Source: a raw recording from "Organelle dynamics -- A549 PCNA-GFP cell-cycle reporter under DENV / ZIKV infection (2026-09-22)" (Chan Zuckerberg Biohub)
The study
A collection of live recordings of A549 human lung adenocarcinoma cells endogenously tagged with PCNA-GFP, left uninfected or infected with dengue or Zika virus at MOI 5 (70,000 cells seeded per well). They were imaged in 3D on a light-sheet and label-free microscope to follow cells and the cell cycle during infection. There are 28 fields per condition, one well each.

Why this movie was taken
It is one field of the dengue well (C3), not chosen for what it shows. Left: PCNA-GFP (white), a reporter of DNA replication foci in S phase. Right: label-free phase of the same field, one plane. No channel reports which cells are infected. 91 frames, 30 min apart, from 3 to 48 h after infection; virus was added before filming. 0.227 µm per pixel. Fluorescence is a projection that may not span the cells' whole depth, reduced in size, with fixed contrast and gamma 0.55; the brightest parts can saturate. Bleaching, drift and focus are uncorrected. Fields of one well may overlap, so they are not independent replicates.

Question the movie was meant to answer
How do the PCNA signal, cell division, and cell shape and number behave over time in a dengue-exposed culture, and does this differ from uninfected or Zika-exposed wells?

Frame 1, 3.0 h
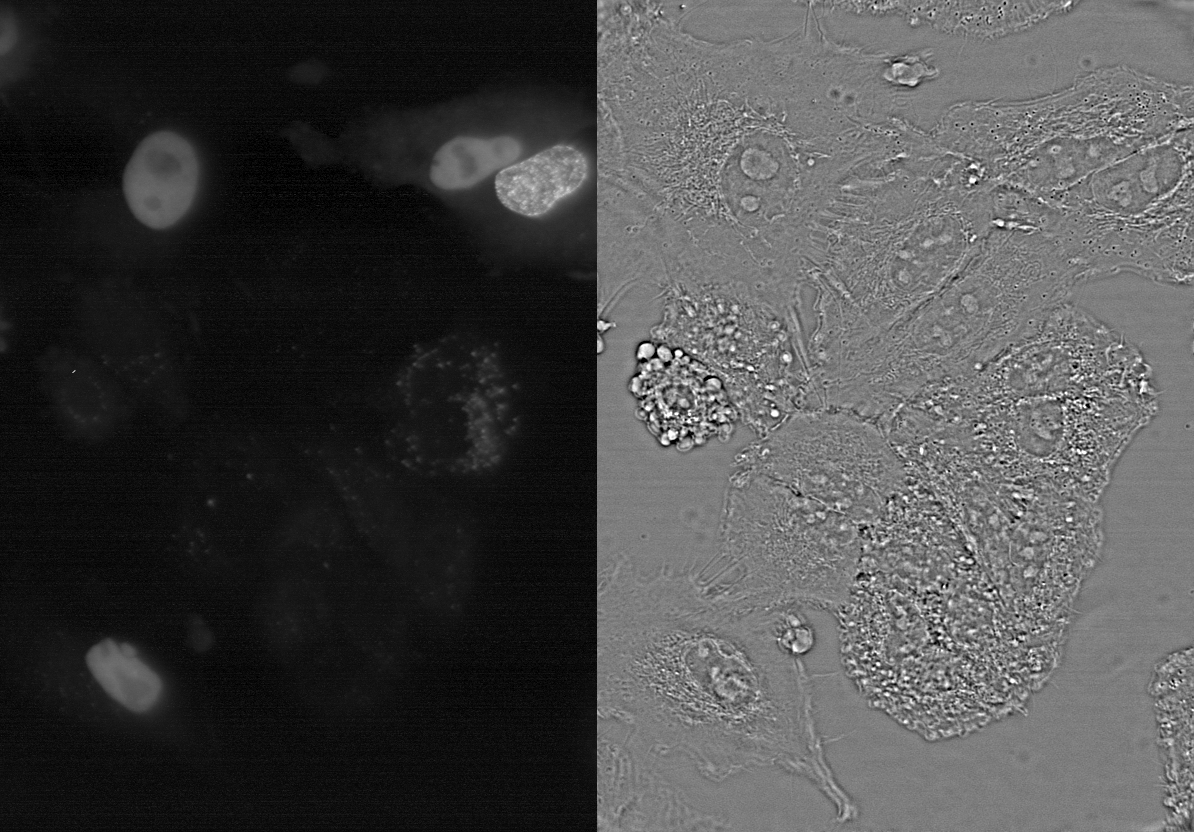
These are A549 lung carcinoma cells, flat and adherent, three hours after exposure to dengue virus. PCNA is the sliding clamp that holds DNA polymerase on its template. It is spread through the nucleoplasm in G1 and G2, gathers into foci at replication sites in S phase, and disperses through the cell at mitosis. Dengue is an RNA virus that copies itself on ER membranes in the cytoplasm, so PCNA reports the host's cell cycle, not viral replication. The movie asks whether exposure changes that cycle, division, shape or survival. In other work, dengue is only entering and beginning translation at this stage, so these features are largely a starting point.

One cell is in S phase: its nucleus is packed with fine PCNA foci, a pattern typical of early to mid S. Its neighbour and two other nuclei carry smooth PCNA that spares the nucleoli, so they are in G1 or G2. Many cells seen in phase have almost no nuclear PCNA; they may be quiescent or lack tagged expression. The cytoplasmic puncta around one dark nuclear region are probably autofluorescent lysosomes. A cluster of cells is heavily granular, and one rounded cell is covered in blebs. It could be dying, or it could be poorly spread after plating or stress; either way it is too early to blame virus.

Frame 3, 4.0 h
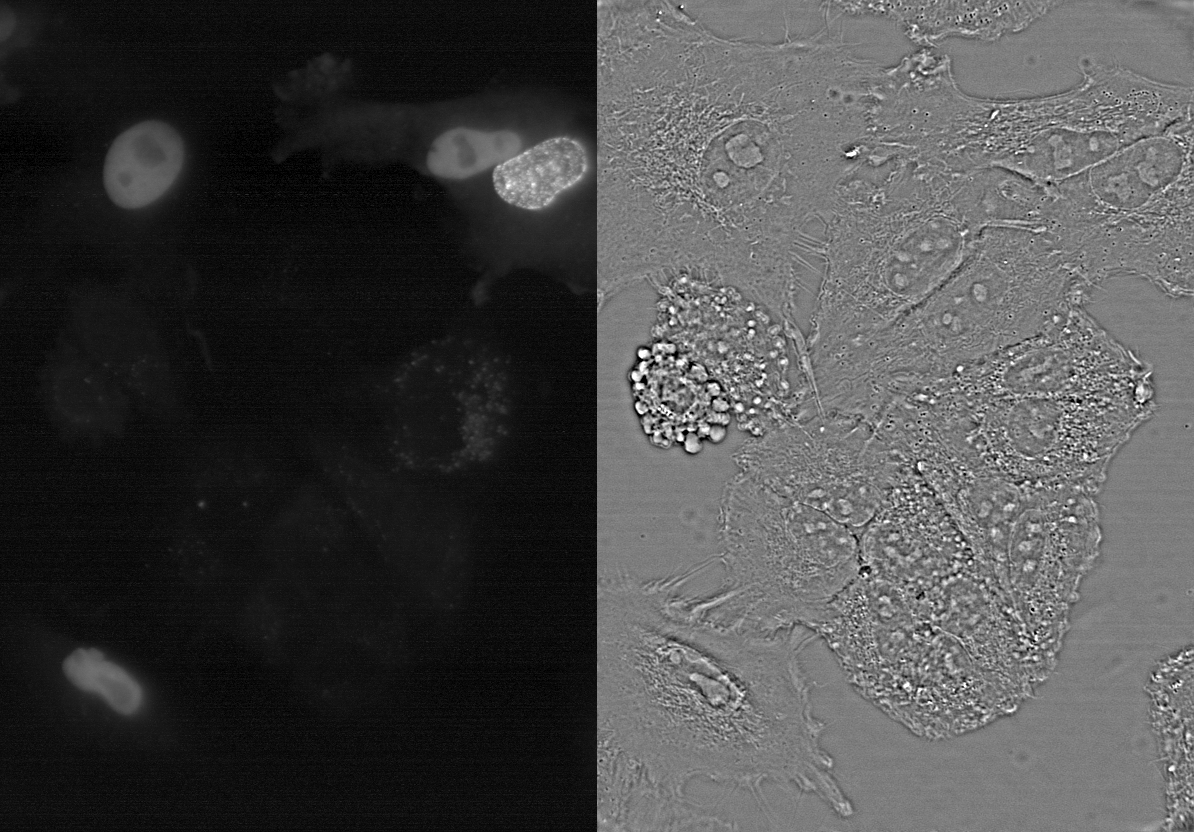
The cell cycle barely advances in this hour, while the cells stay mechanically active. The S-phase nucleus is still packed with PCNA foci, so replication forks are still working. S phase usually lasts many hours, so one hour need not change the pattern. The smooth nuclei form no foci, and no cell enters mitosis.

The PCNA-positive cell beside the S-phase cell pushes its leading edge outward into a ruffled lamella, most likely by actin polymerisation. The isolated cell near the other smooth nucleus broadens its narrow tail into a spread margin as its nucleus shifts and lengthens. The large smooth nucleus turns, carrying its nucleoli with it, probably under cytoskeletal forces.

The blebbing cell keeps its blebs without breaking apart. The granular cytoplasm beside it draws in and its vesicles become more prominent, which suggests contraction and stress; whether these are one cell or two is unclear. Nothing here can yet be assigned to dengue, since healthy cells also move this way.

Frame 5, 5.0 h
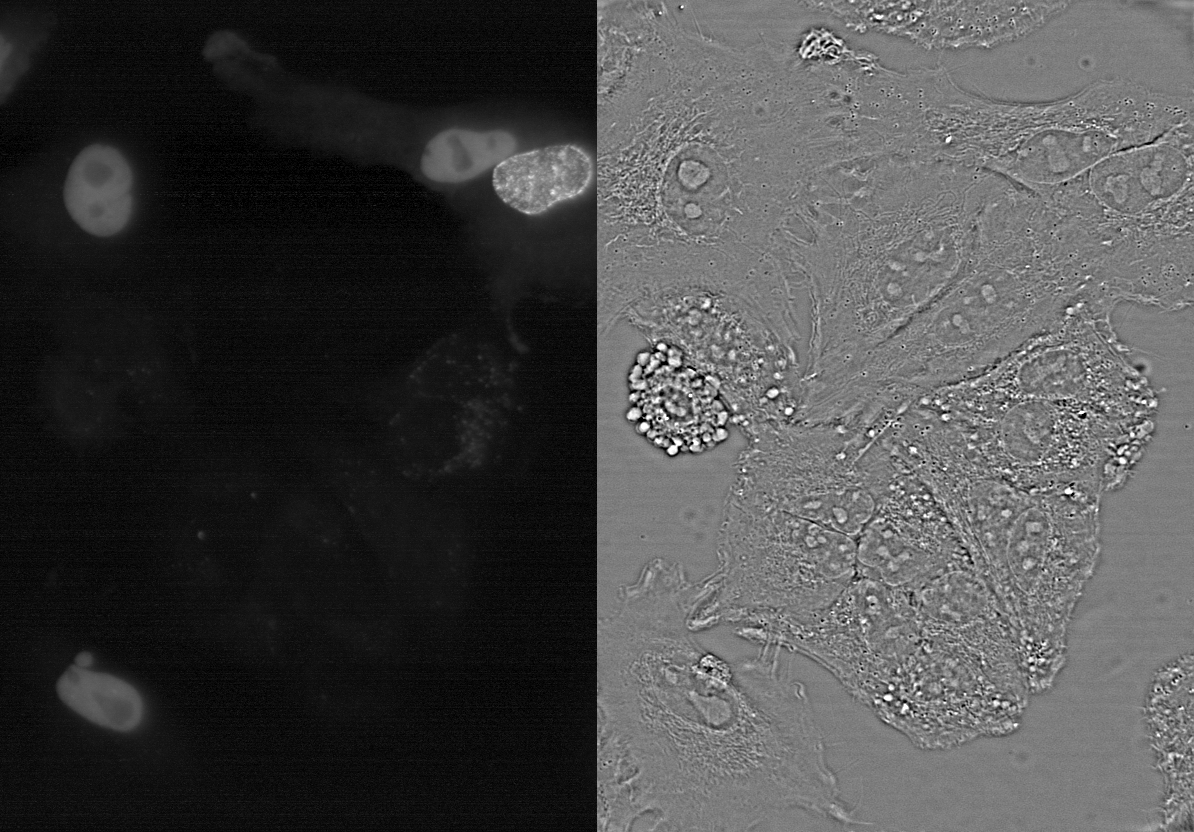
The cells are still mostly remodelling rather than progressing visibly toward division. The S-phase nucleus keeps replicating, but its PCNA foci now look more clumped and concentrated along the nuclear rim, perhaps a shift toward mid-S, when peripheral heterochromatin is copied. The smooth nuclei remain free of foci, and no cell enters mitosis.

The S-phase cell's neighbour advances its lamella into a long arm with a compact, ruffled tip. The isolated cell's nucleus widens and one end rounds into a small PCNA-filled bud, probably a lobe or bleb shaped by cytoskeletal pressure; a micronucleus lying against it is also possible.

In the lower island, bright vesicles gather near the outer margins and the nuclei become clearer, consistent with cells flattening, though a focus shift in this single plane could contribute. The granular cell beside the blebbing one also flattens, suggesting two separate cells and weakening my earlier reading of contraction and stress. The blebbing cell stays intact. None of this identifies a dengue effect.

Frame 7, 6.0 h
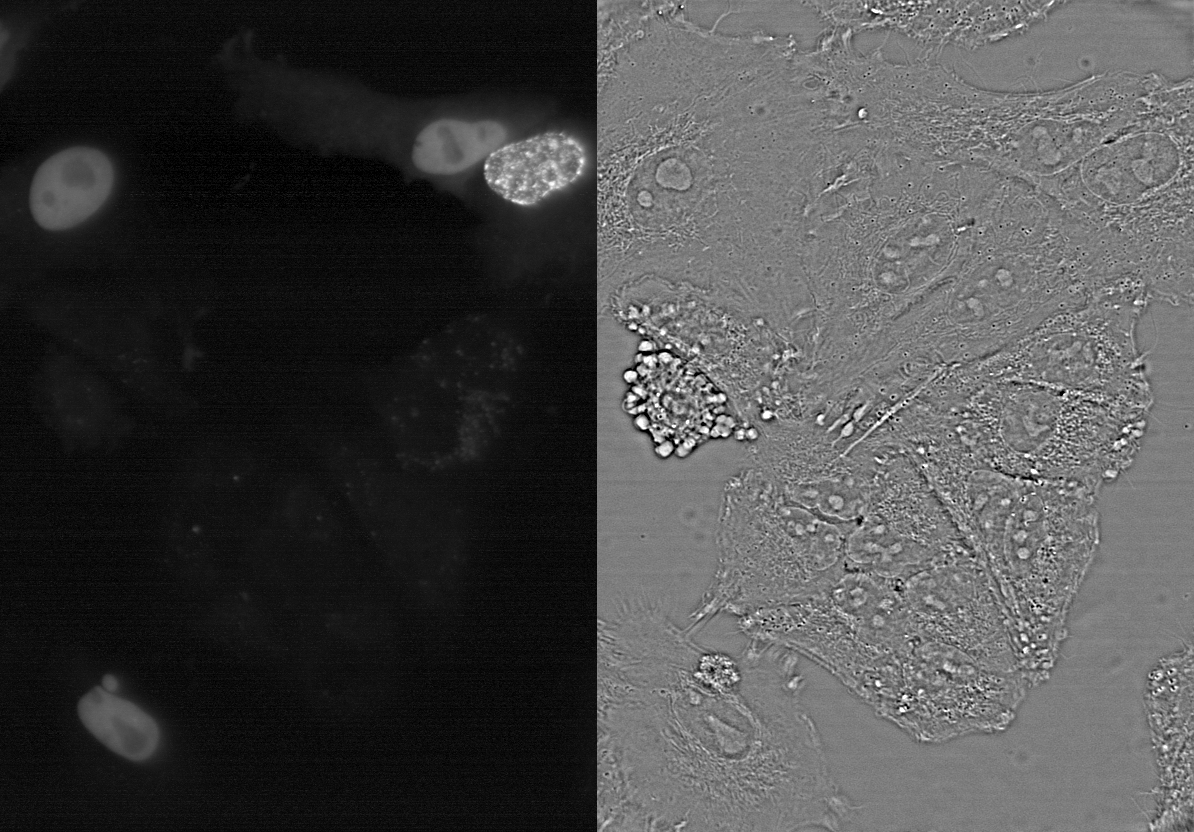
The S-phase cell appears to be moving into a later part of its replication programme. Its PCNA foci are now coarser and brighter, with patches through the nuclear interior as well as at the rim. This suggests replication sites clustering in mid-to-late-replicating heterochromatin, though a focus change could exaggerate the shift. The other tagged nuclei remain free of foci, and no cell enters mitosis.

The S-phase cell's neighbour loses the compact ruffle at the end of its arm by 5.5 h, leaving a dim, ragged edge; the ruffle probably collapsed or flattened into a thin lamella. The large smooth nucleus shifts, turns and broadens, losing its side notch, consistent with changing cytoskeletal load.

The isolated cell's nuclear bud is now more sharply set off by a gap, so a micronucleus or narrow-necked bleb fits better than a broad lobe. A dense vesicle cluster lies alongside and may indent the nucleus.

The blebbing cell persists without visibly fragmenting. These changes do not distinguish infection from ordinary cell behaviour.

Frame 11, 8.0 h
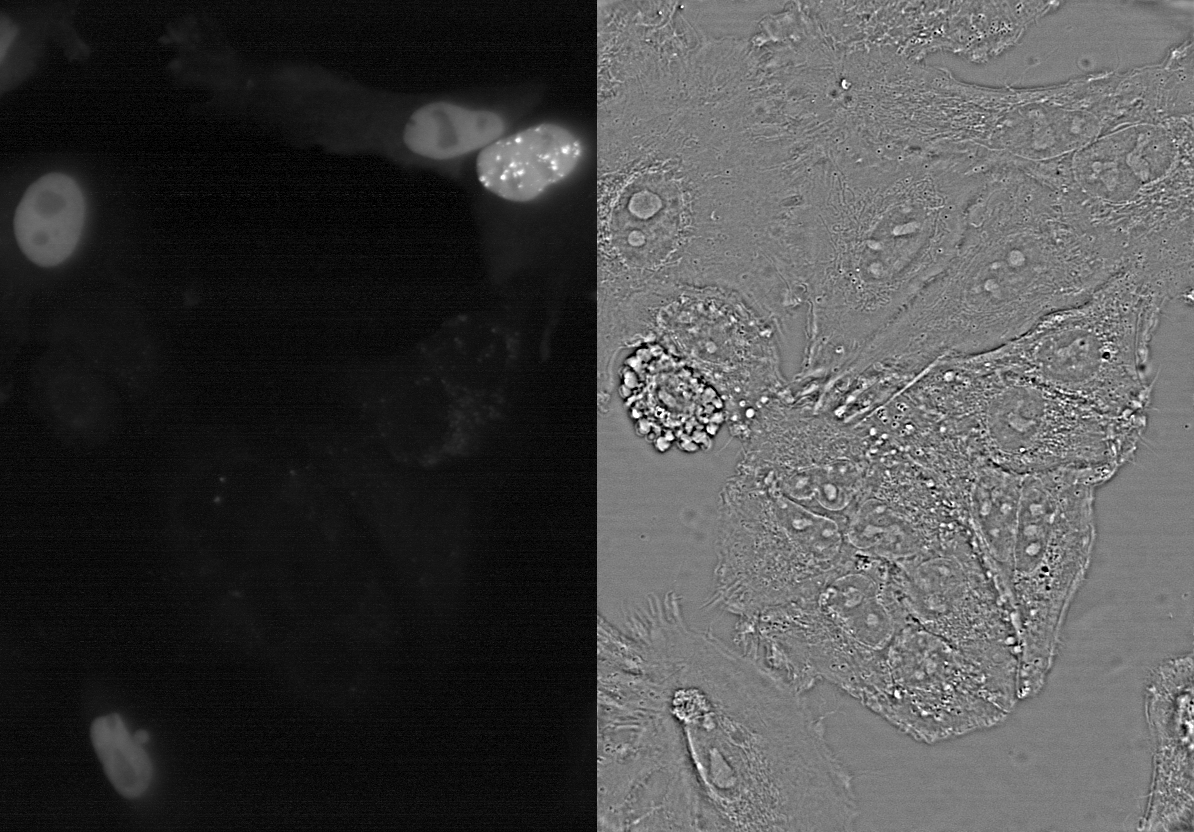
The S-phase cell is finishing its replication programme. Its PCNA foci coarsen through 7.5 h, then by 8.0 h only a few large, bright foci remain over a much stronger diffuse nuclear signal. This supports my earlier progression reading: most replicons have probably finished and unloaded their clamps into the nucleoplasm, while the last heterochromatin is still being copied. A focus change alone would not readily leave such sharp foci over a brighter background. G2 should follow, but has not begun.

Its neighbour extends its arm again with a ragged, ruffled tip, so the earlier ruffle loss was not lasting retraction. The large smooth nucleus shifts after 7.0 h, is briefly puckered at 7.5 h, then lengthens and turns, suggesting cytoskeletal pulling. The isolated cell's nucleus narrows beside a taut ridge, with its small PCNA body still attached or adjacent.

The blebbing cell's blebs become more compact, and it still does not disintegrate. No cell divides, and no dengue effect is identifiable.

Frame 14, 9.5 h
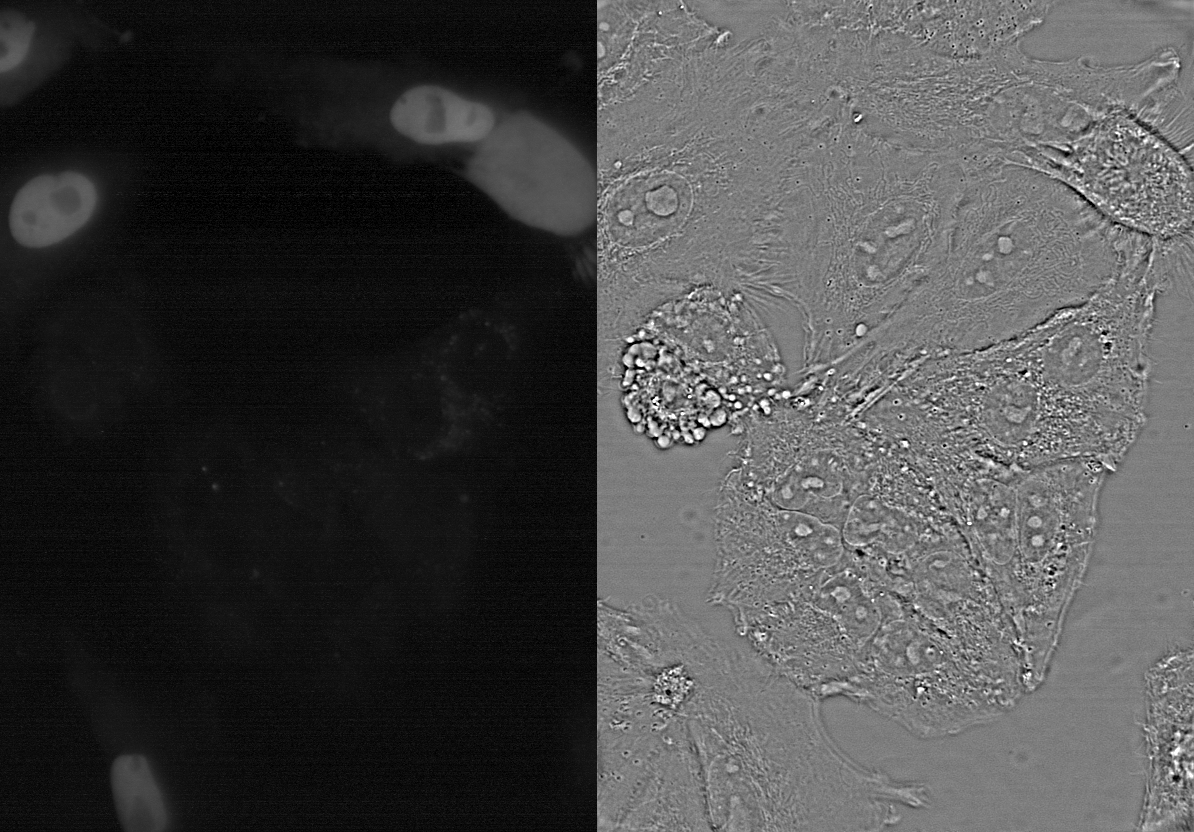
The former S-phase cell completes replication and enters mitosis. Its last PCNA foci are gone by 8.5 h, leaving a bright, smooth nucleus with dark nucleoli, which marks G2. By 9.5 h PCNA fills the contracted cell body, the nucleoli are no longer distinct, and thin retraction fibres tether the cell to its former footprint. The nuclear envelope therefore probably broke down after 9.0 h, and the fainter PCNA fits the same protein diluted into a larger volume. Individual chromosomes are unresolved, so the mitotic stage is uncertain. A focus-free interval of at most 1.5 h is short compared with the several-hour G2 common in cultured human cells, but one cell cannot implicate dengue.

The isolated cell extends a new ruffled arm from its edge while its nucleus moves away from the vesicle cluster. Its small PCNA body is no longer distinct after 8.5 h, perhaps merged or hidden. The blebbing cell remains intact.

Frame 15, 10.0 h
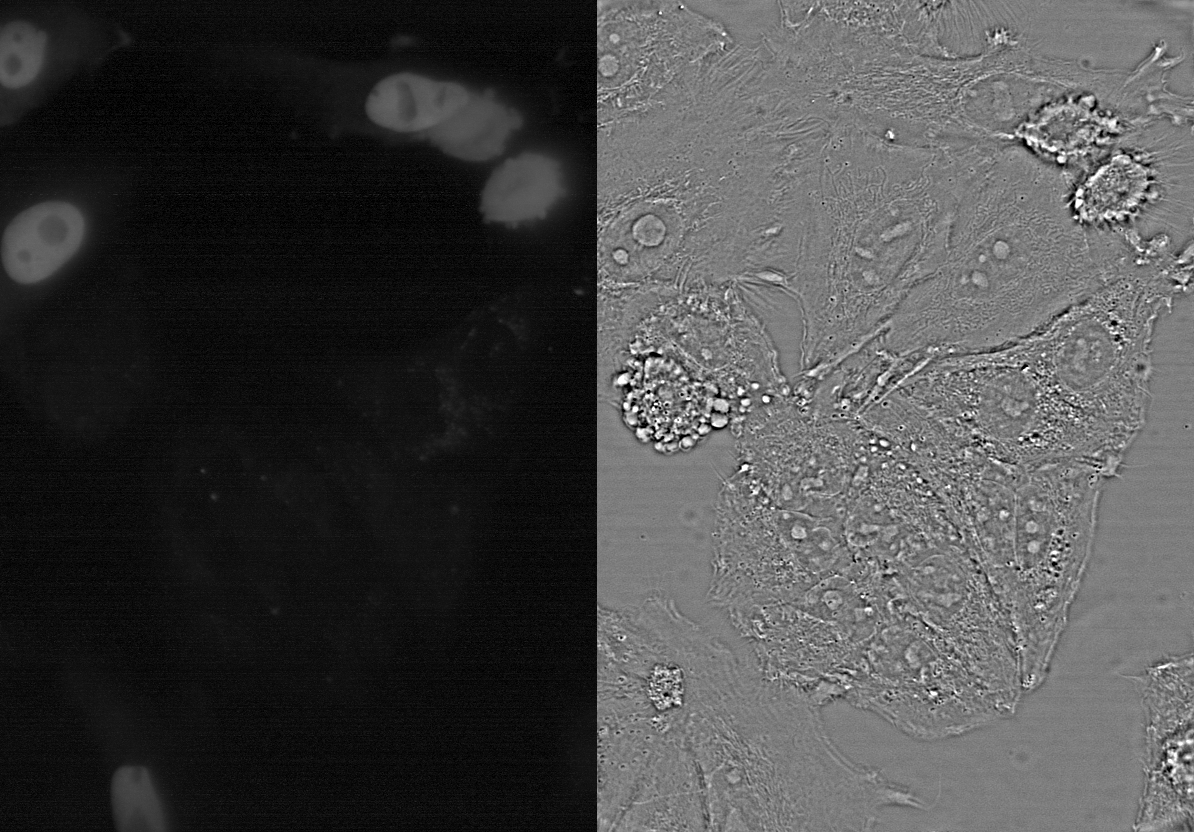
The mitotic cell completes its separation into two daughters, so chromosome segregation and furrow ingression took place within these 30 minutes, though neither was caught directly. Two compact bodies of similar size and PCNA brightness now lie side by side in its place. PCNA still fills each daughter out to its edge, with no sharply bounded nucleus, so the nuclear envelopes have probably not yet reformed enough to import it again. Whether the last cytoplasmic bridge has been cut is unresolved.

Both daughters are studded with short blebs, as is common in late cytokinesis, when cortical actomyosin contracts and pressure escapes at weak spots; this need not mean death. Envelope breakdown after 9.0 h and separation by 10.0 h put mitosis at under an hour, a normal pace, so exposure has not blocked this division.

The neighbour's nucleus shifts away but overlaps one daughter in projection. The other tagged nuclei remain free of foci, and the older blebbing cell persists.

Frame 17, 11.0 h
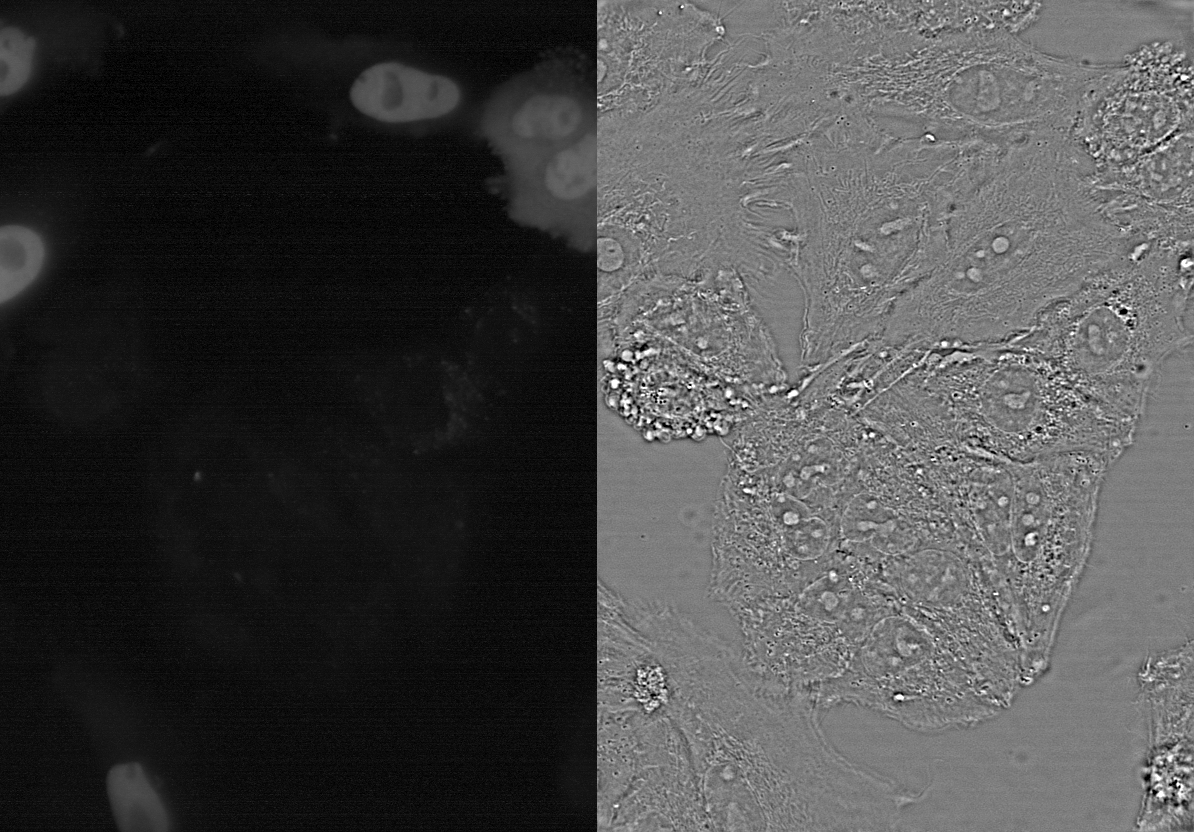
The two daughters leave mitosis and enter early G1. By 10.5 h each has a PCNA-enriched nucleus, and by 11.0 h dark nucleoli stand out within it, so the envelopes have reformed, import has resumed and nucleoli are being rebuilt. Considerable PCNA remains in the cytoplasm, so re-import is probably incomplete. The daughters also flatten quickly: short blebs give way to broad, ragged margins by 10.5 h, as expected when cortical tension falls and adhesions and actin protrusions regrow. They remain pressed together, leaving final abscission unresolved.

The older blebbing cell broadens, its blebs shrink and its nuclear region becomes clearer. With its long survival, this favours a cell re-spreading after stress or late plating over one that is dying, although focus could contribute.

The large smooth nucleus travels away from the central cells while its trailing cytoplasm forms folds, consistent with migration. Mitotic exit appears normal here, though this cell's infection status is unknown.

